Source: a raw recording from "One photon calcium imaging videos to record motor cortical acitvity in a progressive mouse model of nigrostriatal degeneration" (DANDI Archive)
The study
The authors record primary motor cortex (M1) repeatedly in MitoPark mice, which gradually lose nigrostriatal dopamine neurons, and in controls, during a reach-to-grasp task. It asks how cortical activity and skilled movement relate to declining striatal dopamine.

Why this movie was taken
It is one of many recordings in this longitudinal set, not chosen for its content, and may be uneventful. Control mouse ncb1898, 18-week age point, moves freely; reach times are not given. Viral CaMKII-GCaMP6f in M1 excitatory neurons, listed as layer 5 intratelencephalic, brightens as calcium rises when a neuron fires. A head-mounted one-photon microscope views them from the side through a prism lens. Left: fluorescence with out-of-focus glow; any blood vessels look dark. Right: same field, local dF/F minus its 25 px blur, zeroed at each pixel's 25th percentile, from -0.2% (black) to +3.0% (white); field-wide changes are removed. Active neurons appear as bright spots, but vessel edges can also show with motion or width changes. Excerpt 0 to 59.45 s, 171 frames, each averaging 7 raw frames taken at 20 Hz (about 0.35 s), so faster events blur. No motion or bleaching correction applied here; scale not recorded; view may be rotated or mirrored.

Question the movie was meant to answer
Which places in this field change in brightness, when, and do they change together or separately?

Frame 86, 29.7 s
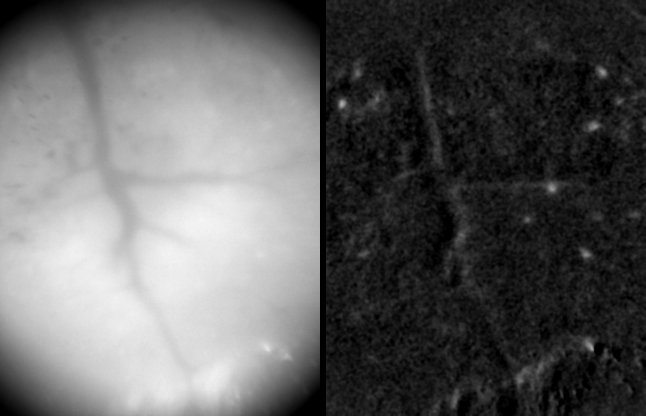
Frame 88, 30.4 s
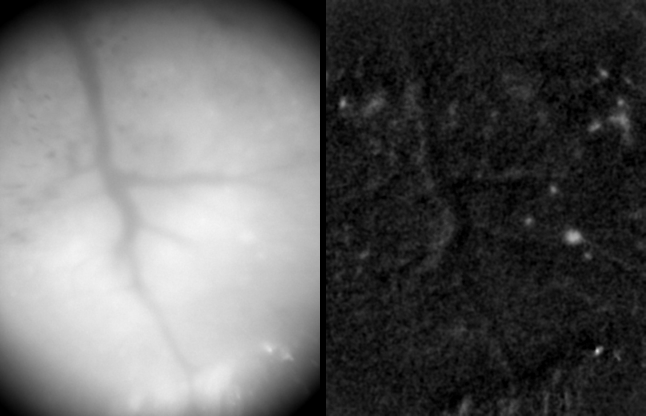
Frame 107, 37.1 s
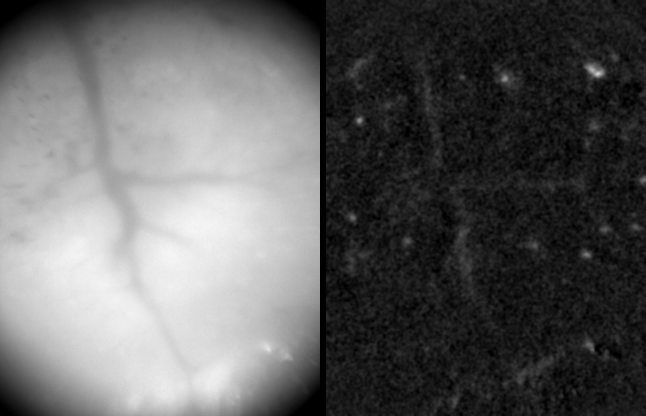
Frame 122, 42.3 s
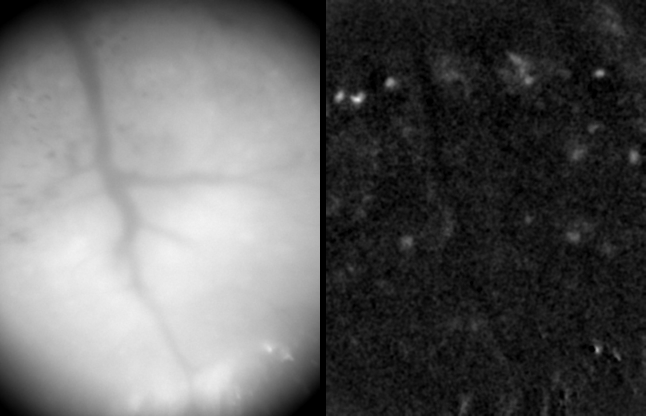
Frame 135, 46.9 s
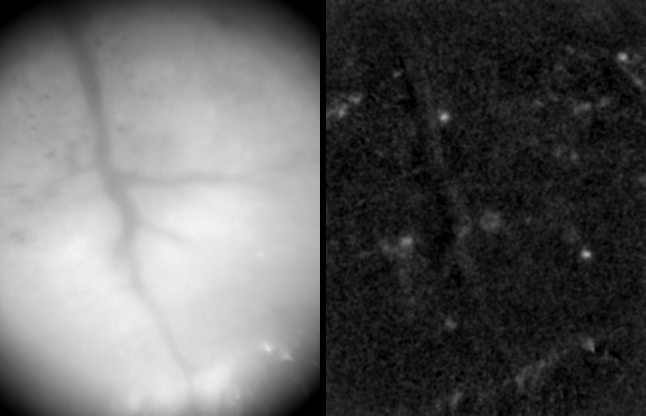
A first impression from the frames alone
A faint small site accompanies, and may precede, bursts of the larger neighbouring neuron. Seen: the faint site is lit at the same place near 29.7-32.2, 42.3-45.8 and 52.5-54.2 s, the periods when the larger pair neuron is also active. At 29.7 s it is visible before that neuron comes on (silent then, moderate at 30.1 s in the notes). At 52.5 s it is visible while the neuron is still weak, just before the strong signal at 52.8 s. It is not visible at 0 s, when the neuron is bright, so the link is not fixed. Inference: the site lies roughly in line with the thin process leaving the other side of the soma, so it could be a stretch of that neuron's own dendrite crossing the focal plane, with dendritic calcium sometimes leading the soma. It could equally be a second neuron with shared input. The notes report no reliable order for pairs, but this weak site may have been too dim to count.

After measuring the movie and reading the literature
Faint site sometimes lights before its larger neighbour
In one minute of mouse motor-cortex imaging, a faint spot was lit about a second before a larger nearby neuron at two of its six rises, but it was also active without that neuron and unrelated to it in the first half, so it is more likely a separate cell than part of the same one.

The test that would decide this, many onsets at 20 Hz over the whole session, cannot be run here, and the tests that can be run do not support a systematic lead. Over six onsets of the large neuron, the faint site is clearly lit beforehand at two; the averaged pre-onset test gives p 0.165. The two sites correlate at 0.77 in the second half of the clip but only 0.10 in the first.

What is seen is solid. The site is a round spot about 7 px wide, 48 px from the neuron, peaking at 0.88% dF/F against noise of 0.06%. Plain fluorescence shows the same trace (r 0.99), so the display filter did not make it. In frames 84-86 it rises to 0.58% while the neuron is flat until 87, and in 120-121 it is lit before the neuron's event at 122. Two of six onsets are ambiguous (126, 152) and two show no lead (15, 26). Averaging seven raw frames into 0.35 s blurs timing but cannot create leads of two or three frames. Choosing this one-minute excerpt, and this pair, could make an ordinary coincidence look special: five other pairs in the field correlate more strongly, and in four other movies 29 of 162 comparable near pairs have a partner lit before at least half the onsets, near the shifted control in three of four.

What the site is remains inferred. Scattered light is excluded, because it is lit with the neuron dark (84-86, 101-104, 114-116) and dark with the neuron bright (1-8). For a dendrite of the same neuron speak the two leads, the small size, rough alignment, and its being the neuron's best partner of 67 spots. Against it, no process joins the two, and the process that does leave the neuron is silent while the site is lit alone: -0.016 +/- 0.011 where 0.067 is expected. That is another branch, so a local dendritic event is not excluded. I put a separate small or out-of-plane cell at about 78% and the neuron's own process at 10%. A slight focus drift may have helped hide the site early.

The nearest known work is PMC12192352, coactive and sequential cells in macaque motor cortex; for the dendrite reading it is PMC6821494. The source paper reports correlations and timed clusters, with no such pair in the passages read. What remains new is one example, in one animal.

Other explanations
1. A stretch of A's own dendrite or axon: about 10%. For: the two leads, best partner, small size, rough alignment; sustained dendritic calcium before or after the soma is published. Against: S silent when A is bright, no joining process, A's visible process silent during S's leads. That process is a different branch, so a local event elsewhere is not excluded.
2. Scattered light from A: under 2%. S is lit while A is dark and absent while A is bright, and is a compact spot.
3. Motion, focus or display: about 5%. Shifts about 1 px or less; S-motion r up to 0.37. Image sharpness varies only a few percent per 20-frame block, but correlates weakly with S (r 0.26 to 0.35 in three regions; the local region includes S and A themselves), so a small focus drift could contribute to S being unseen early. It would not make S lead A.
4. Direct drive of A by S: under 5%, untestable at 0.35 s frames.
Whichever identity holds, the lead itself may be chance: prolonged S activity meeting abrupt A onsets. Pre-onset p 0.165; lag asymmetry 0.12 is the 75th percentile of correlated pairs here. With four automatically found onsets (26, 87, 126, 151; one contaminated, one lacking a clear lead) 2.5% of all ordered pairs and 8% of pairs with r over 0.4 score as high.

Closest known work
Nearest: PMC12192352 (opened in passages). One-photon GCaMP6f in deep-layer macaque SMA/M1; coactive pairs and recurring ordered sequences, both unrelated to distance. Same kind (coactive, sometimes ordered cells); differs in species and in testing recurrence. What is left as new here: only one more example, untested for recurrence.
PMC6821494 (opened in passages): two-photon imaging of dendrites with soma or trunk in mouse motor cortex; most dendritic transients coincide with global events, independent ones are rare and often sustained, offset by hundreds of ms to seconds. Nearest for the dendrite reading; there continuity with the neuron was established, here it is not.
PMC13252005 (source paper, opened in passages): correlated cells and clusters with different peak times in this dataset; no single pair.
PMC6974354 (opened in passages): V1 layer 5 soma, trunk and tuft highly coupled, with fewer transients in the tuft. Argues against frequent S activity without A, but for a different area and compartment.
PMC13537764 (opened in passages): tuft and soma of frontal L5 ET neurons encode different signals; different class.

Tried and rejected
Cannot be run: full 20 Hz session (the reader's decisive test), anatomy, reach times.
Run and against a systematic link: six-onset pre-onset test p 0.165; first-half r 0.10; AR-deconvolved lag profile broad, centred on -1 to +1 frame, no clear lead.
Rejected: scatter; blur subtraction hiding S; frame motion as the cause of S. Focus: tested, only a small contribution possible.
A's process as a dendritic reference: r with A 0.53 at lag 0 and 0.54 with the process one frame earlier. That slight earliness fits its faster decay but was not proved to; it is silent before A's onset at 87.
Candidate positive control in the 14-week movie (r 0.95-0.97): rejected, one shared decay at clip start dominates. So no confirmed soma-dendrite pair was available for comparison beyond A's visible process.
A first cross-movie script failed on an indexing error, rerun in a check.

